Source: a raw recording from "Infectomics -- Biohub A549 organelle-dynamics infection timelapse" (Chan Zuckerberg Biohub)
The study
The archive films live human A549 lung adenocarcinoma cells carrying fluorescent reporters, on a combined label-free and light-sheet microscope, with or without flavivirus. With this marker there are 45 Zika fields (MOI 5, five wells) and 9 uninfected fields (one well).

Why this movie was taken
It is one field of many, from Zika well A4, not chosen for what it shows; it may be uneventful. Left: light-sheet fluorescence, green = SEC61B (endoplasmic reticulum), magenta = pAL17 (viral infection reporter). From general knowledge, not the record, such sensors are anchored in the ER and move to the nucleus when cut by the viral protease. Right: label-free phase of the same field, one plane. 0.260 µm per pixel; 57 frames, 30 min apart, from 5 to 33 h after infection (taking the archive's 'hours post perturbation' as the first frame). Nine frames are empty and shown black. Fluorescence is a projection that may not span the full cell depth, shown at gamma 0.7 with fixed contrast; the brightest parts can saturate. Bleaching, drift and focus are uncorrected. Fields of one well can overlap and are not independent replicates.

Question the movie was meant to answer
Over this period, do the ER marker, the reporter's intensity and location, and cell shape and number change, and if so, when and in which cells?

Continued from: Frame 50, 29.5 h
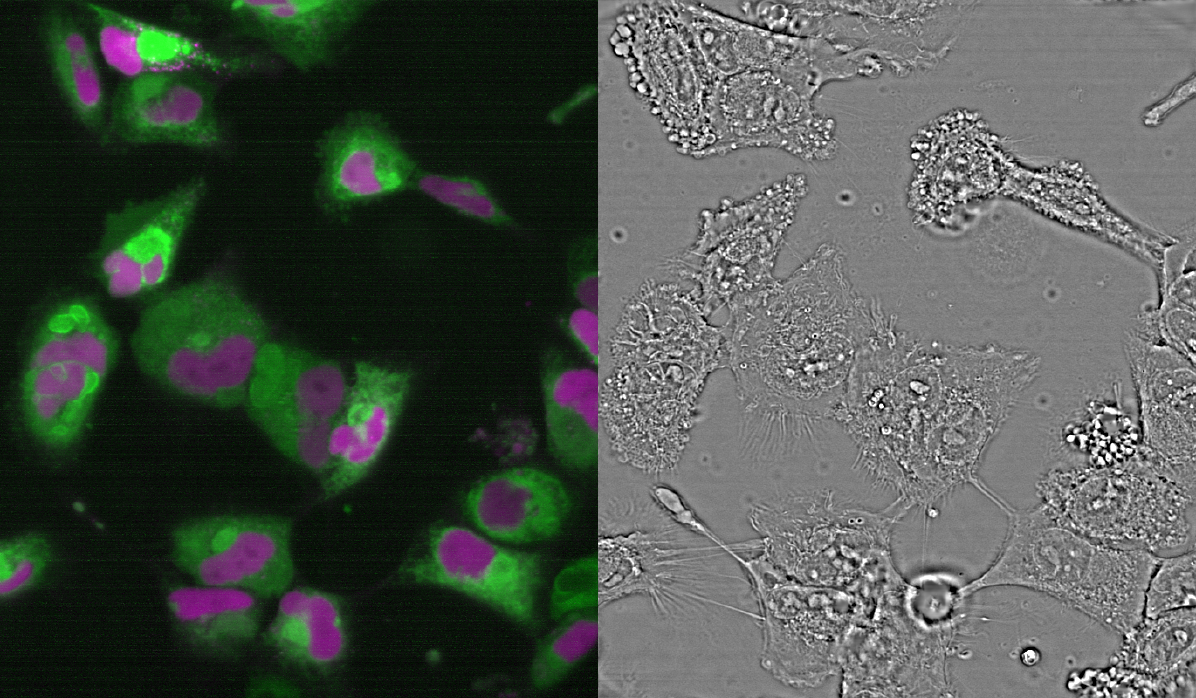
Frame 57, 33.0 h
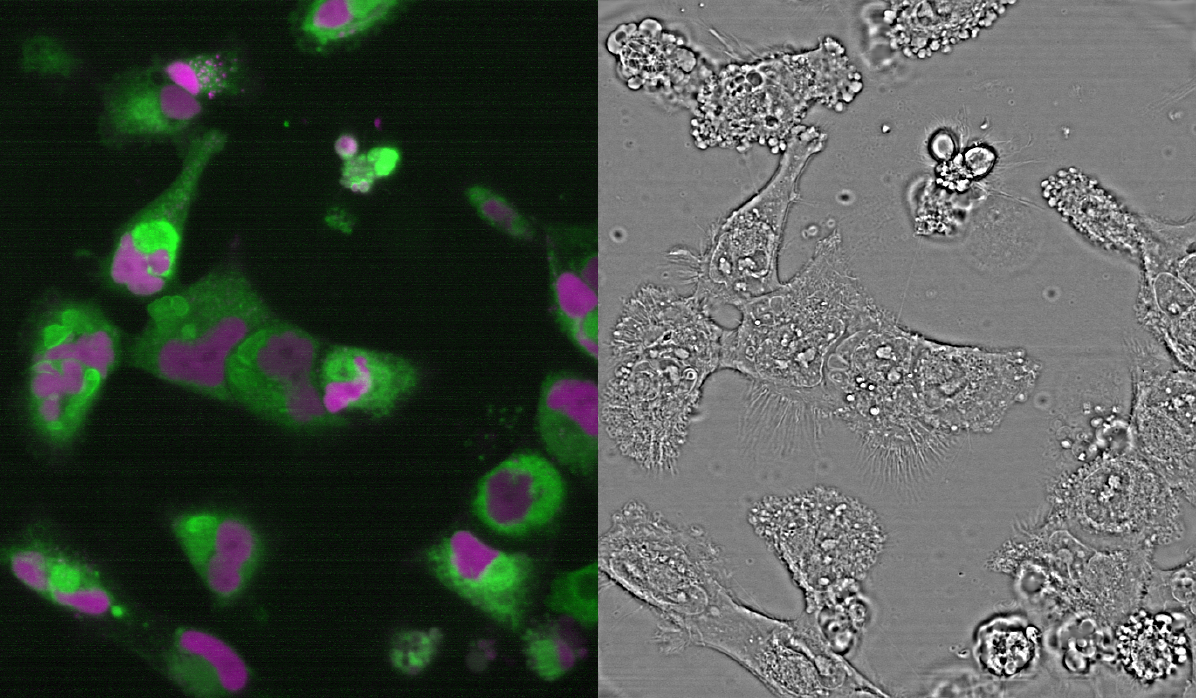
Death now affects more cells, while others remain spread and are reorganising their ER. The cell left behind when the bridge parted is still attached with a bounded nucleus at 31.0 h; by 32.0 h it is a cluster of blebs with SEC61B and pAL17 in separate bodies, probably apoptosis. Its dimmer partner survives and pulls away. At the upper left, the blebbing cell rounds again, spreads briefly by 32.0 h, then retracts and loses nuclear pAL17 by 33.0 h, probably in lytic death, so repeated recovery did not save it. Its neighbour's dense SEC61B mass breaks into puncta as it blebs; whether it will recover is unknown.

In the broad central cell, SEC61B-rimmed ovals appear near its margin by 32.0 h and persist, resembling those at the left edge, and the cell beside it has similar compartments. That makes a shared cause more plausible, and ER-derived vacuolation is known in Zika infection [PMC6971992].

Over the movie, reporter relocation comes first, then compact SEC61B masses, then dilated ER and most deaths. Uninfected cells of the same experiment keep pAL17 out of their nuclei and fill the field instead of thinning out, so infection is the likeliest cause, though no viral antigen is stained in these cells.

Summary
In these A549 cells, SEC61B traces the ER and nuclear envelope, and pAL17 reports protease activity if cleavage frees it to enter the nucleus. At 5 h most cells carry pAL17 in the ER-rich cytoplasm, partly as puncta, around dimmer nuclei. From about 8.5 h it moves into nuclei, first in a few undivided cells at the free edge, then by 15 h in most reporter-bearing cells, and in the last dim ones between about 19 and 26 h. The same shift occurs in two other Zika wells and in none of three uninfected fields.

Cells keep migrating, and several divide or probably divide between 6 and 18 h. Two later mitoses start with reporter-rich nuclei; pAL17 disperses, then refills the daughters' nuclei within about an hour. SEC61B condenses into compact juxtanuclear masses, clearest by 20.5 h, and rimmed ovals appear from about 22.5 h. Blebbing is often reversible, but deaths accumulate from 17 h. This order fits spreading infection followed by ER remodelling and death.

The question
Largely answered. Tracked nuclei go from about 0.7–0.9 of their cytoplasmic pAL17 at 8.5 h to 1.5–5 times it at 15 h in early cells, and to about 2 by 26 h in the long-dim cell. The pixel correlation between pAL17 and SEC61B falls from about 0.75 at 8 h to 0.2 at 15 h and near 0 at 25 h, but stays about 0.5–0.7 in uninfected fields. Uninfected daughters do not keep reporter-rich nuclei, so mitosis is not the cause. A related sensor enters nuclei from about 8 h, half-maximal near 14 h, in dengue-infected cells [PMC9640912]. Total pAL17 also fades in uninfected fields, so that loss is not viral. A few lower cells carry almost no reporter and cannot be judged. SEC61B grows more concentrated, unlike in most uninfected fields. Cells cover about 64% of the field near 12–15 h and 36% at 33 h, while uninfected fields fill in; division, death and migration all contribute. Viral protease activity is the likeliest cause, though no antigen was stained.

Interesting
1. Compact SEC61B masses sit in nuclear concavities here and in other Zika wells, after pAL17 has left the ER. Indented nuclei also occur in uninfected fields, but such dense masses were not seen there late in the recording. Zika is known to concentrate ER in perinuclear replication compartments [PMC10754076], clustered on one side of the nucleus in A549 cells [PMC13288479]. Confidence is fairly high for a viral effect, moderate for this identity. Staining NS3 and double-stranded RNA would test it.

2. SEC61B-rimmed ovals persist for hours at the left edge and appear in the central cells later. They may be dilated ER, as in Zika-induced vacuolation [PMC6971992]. Confidence is moderate for dilation and for a viral cause. Correlative electron microscopy and a protease or replication inhibitor would help.

3. Two cluster cells divide between 15.5 and 18.5 h after their nuclei had filled with reporter in interphase. Protease activity, if that is what the reporter marks, does not immediately block mitosis. Division is certain; infection is likely but not shown directly. Tracking a cell-cycle reporter, then staining viral antigen in the same lineages, would test it.

4. Relocation starts at least ten hours apart in neighbouring cells. Uneven virus entry, second-round infection or different reporter levels could cause this. Tracking onset in every cell, with entry blocked after the first hours, would separate these.

